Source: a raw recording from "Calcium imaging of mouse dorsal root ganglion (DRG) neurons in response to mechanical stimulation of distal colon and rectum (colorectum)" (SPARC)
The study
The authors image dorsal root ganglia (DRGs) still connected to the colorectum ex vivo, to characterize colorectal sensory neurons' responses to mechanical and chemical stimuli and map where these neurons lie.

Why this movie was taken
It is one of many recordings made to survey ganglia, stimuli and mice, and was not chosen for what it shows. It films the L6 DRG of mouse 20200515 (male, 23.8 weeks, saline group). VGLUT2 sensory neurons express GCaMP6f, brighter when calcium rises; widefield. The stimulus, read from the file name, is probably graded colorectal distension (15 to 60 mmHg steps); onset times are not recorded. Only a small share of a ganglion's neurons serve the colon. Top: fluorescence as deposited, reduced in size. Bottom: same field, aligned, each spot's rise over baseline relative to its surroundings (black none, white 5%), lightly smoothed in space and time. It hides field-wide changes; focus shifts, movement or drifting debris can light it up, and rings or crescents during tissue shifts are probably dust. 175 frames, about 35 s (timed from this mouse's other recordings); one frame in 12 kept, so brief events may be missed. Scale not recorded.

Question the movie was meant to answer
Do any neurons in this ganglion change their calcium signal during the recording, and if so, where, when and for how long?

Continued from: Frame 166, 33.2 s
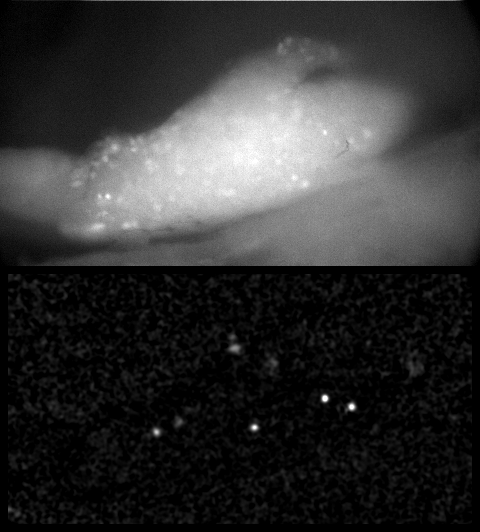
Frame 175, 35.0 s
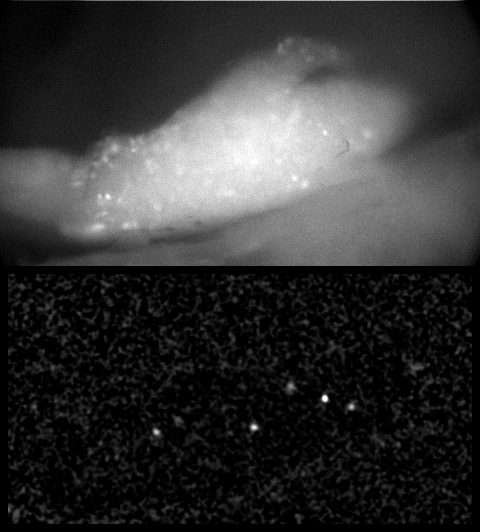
Two neurons keep their calcium raised to the end of the movie: the mid-body soma and the one nearer the dark strand hold for about 6 s in all and remain distinct bodies in the raw fluorescence, about 6% and 14% above their surroundings. The spot nearer the crowded cluster also lasts. Repeated spiking is the likeliest cause; slow focus drift is unlikely, because the other bright somata keep their contrast within 1%.

Other cells keep their own timing. The deeper cell that fired in the earlier rounds starts again at about 33.8 s and stays raised to 35.0 s, now without the lobe cell. The upper-margin burster declines from about 34.2 s while its neighbour nearer the edge holds, and both are low by 35.0 s. That last drop may be exaggerated, because the map is noisier at the end.

The strand-side soma falls to about half its level by 35.0 s while the strand stays unchanged, as a cell slowing its firing would. The two sustained somata began during the fourth round and outlast it by more than 4 s, so they may be afferents discharging beyond a strong stretch, but without a pressure record they cannot be called colonic afferents.

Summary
The L6 ganglion holds sensory neuron somata; spikes from their peripheral endings can invade the soma and open voltage-gated calcium channels, which GCaMP6f reports. Most somata, including the bright crowded ones, stayed steady. Early on, an upper-margin neuron burst repeatedly (0.8–9 s) in a ganglion that was mostly still until about 8.1 s. Small groups then brightened together in rounds at about 8.6–11.3, 12.5–14.7, 22.7–24.9 and 25.7–32.2 s, the last being the widest. The whole ganglion shifted slightly in each round, most in the fourth, and sprang back as each ended. Shift and focus explain the compact signals poorly: other bright somata changed contrast by less than 0.5% on average while responders gained about 4–18%. A common mechanical drive, probably graded distension, would account for both. Between rounds, cells followed separate courses (15–22 s). From about 28 s two separate somata rose and stayed raised to the end.

Three upper-margin places were active: one only at 0–1.6 s, the burster just above it (0.8–9 and 33–35 s), and a cell nearer the edge (12.5, 18.5, 22.5–28 and 31–35 s). The small soma active from 19.3 s is the one nearer the dark strand at the end.

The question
Yes, probably. The strongest cases are the soma nearer the dark strand (19.3 to about 24.5 s, then 27.5 s to the end), the mid-body soma (27.7 s to the end) and the upper-lobe cell (all four rounds, 1.5–4 s each, with a separate peak at 20.6 s). Good cases are the deeper cell (the four rounds, 15–18.5 s and from 33.8 s), the strand-side soma (13.2–14.3, 20.3–25 s and 26 s to the end), the lobe-base and mid-body pair in the fourth round, and the burster. A spot nearer the crowded cluster lasts from 29.6 s to the end. The blunt-end patches are unreliable, and the spot within the crowded cluster (26.3–30.8 s) is doubtful. Onset times are not recorded, but other distension recordings of this ganglion show comparable blocks of activity and movement, often about 5 s long with ends about 6.5 s apart, while a shear recording lacks that pattern. The published protocol steps 15, 30, 45 and 60 mmHg for 5 s each (PMC6513768). Three rounds here end near 11, 24 and 30.6 s, which fits that sequence; the second ends early. The link to distension is therefore likely, not proven.

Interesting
1. Recruitment grows from round to round: about 3, 6, 9 and 19 compact signals. The lobe and deeper cells answer every round, whereas the lobe-base signal (0, 2, 7 and 14%) and the strand-side soma (0, 4, 10 and 14%) grow, and others join only in the fourth. Low- and high-threshold afferents under rising pressure would do this. Confidence is moderate, since the ganglion also moved most in the fourth round. A pressure record with a calcium-insensitive fluorophore would test it. Colonic contractions are less likely if the bath held nifedipine, as in PMC6513768.

2. The two sustained somata outlast the fourth round by more than 4 s. They may show after-discharge following strong stretch, or spontaneous firing, perhaps because dissection cut their other branches. Confidence is high for a calcium rise and low for its cause. Longer recordings after a single step, and block of colonic nerve conduction, would help.

3. Close neighbours sometimes rise together, as at the lobe's base and in the mid-body pair at 28.0 s. In other DRG work, gap junctions involving satellite glia can couple neurons, especially after injury. Confidence is very low, since shared input also fits. Confocal imaging with carbenoxolone, plus paired recordings, would test it.

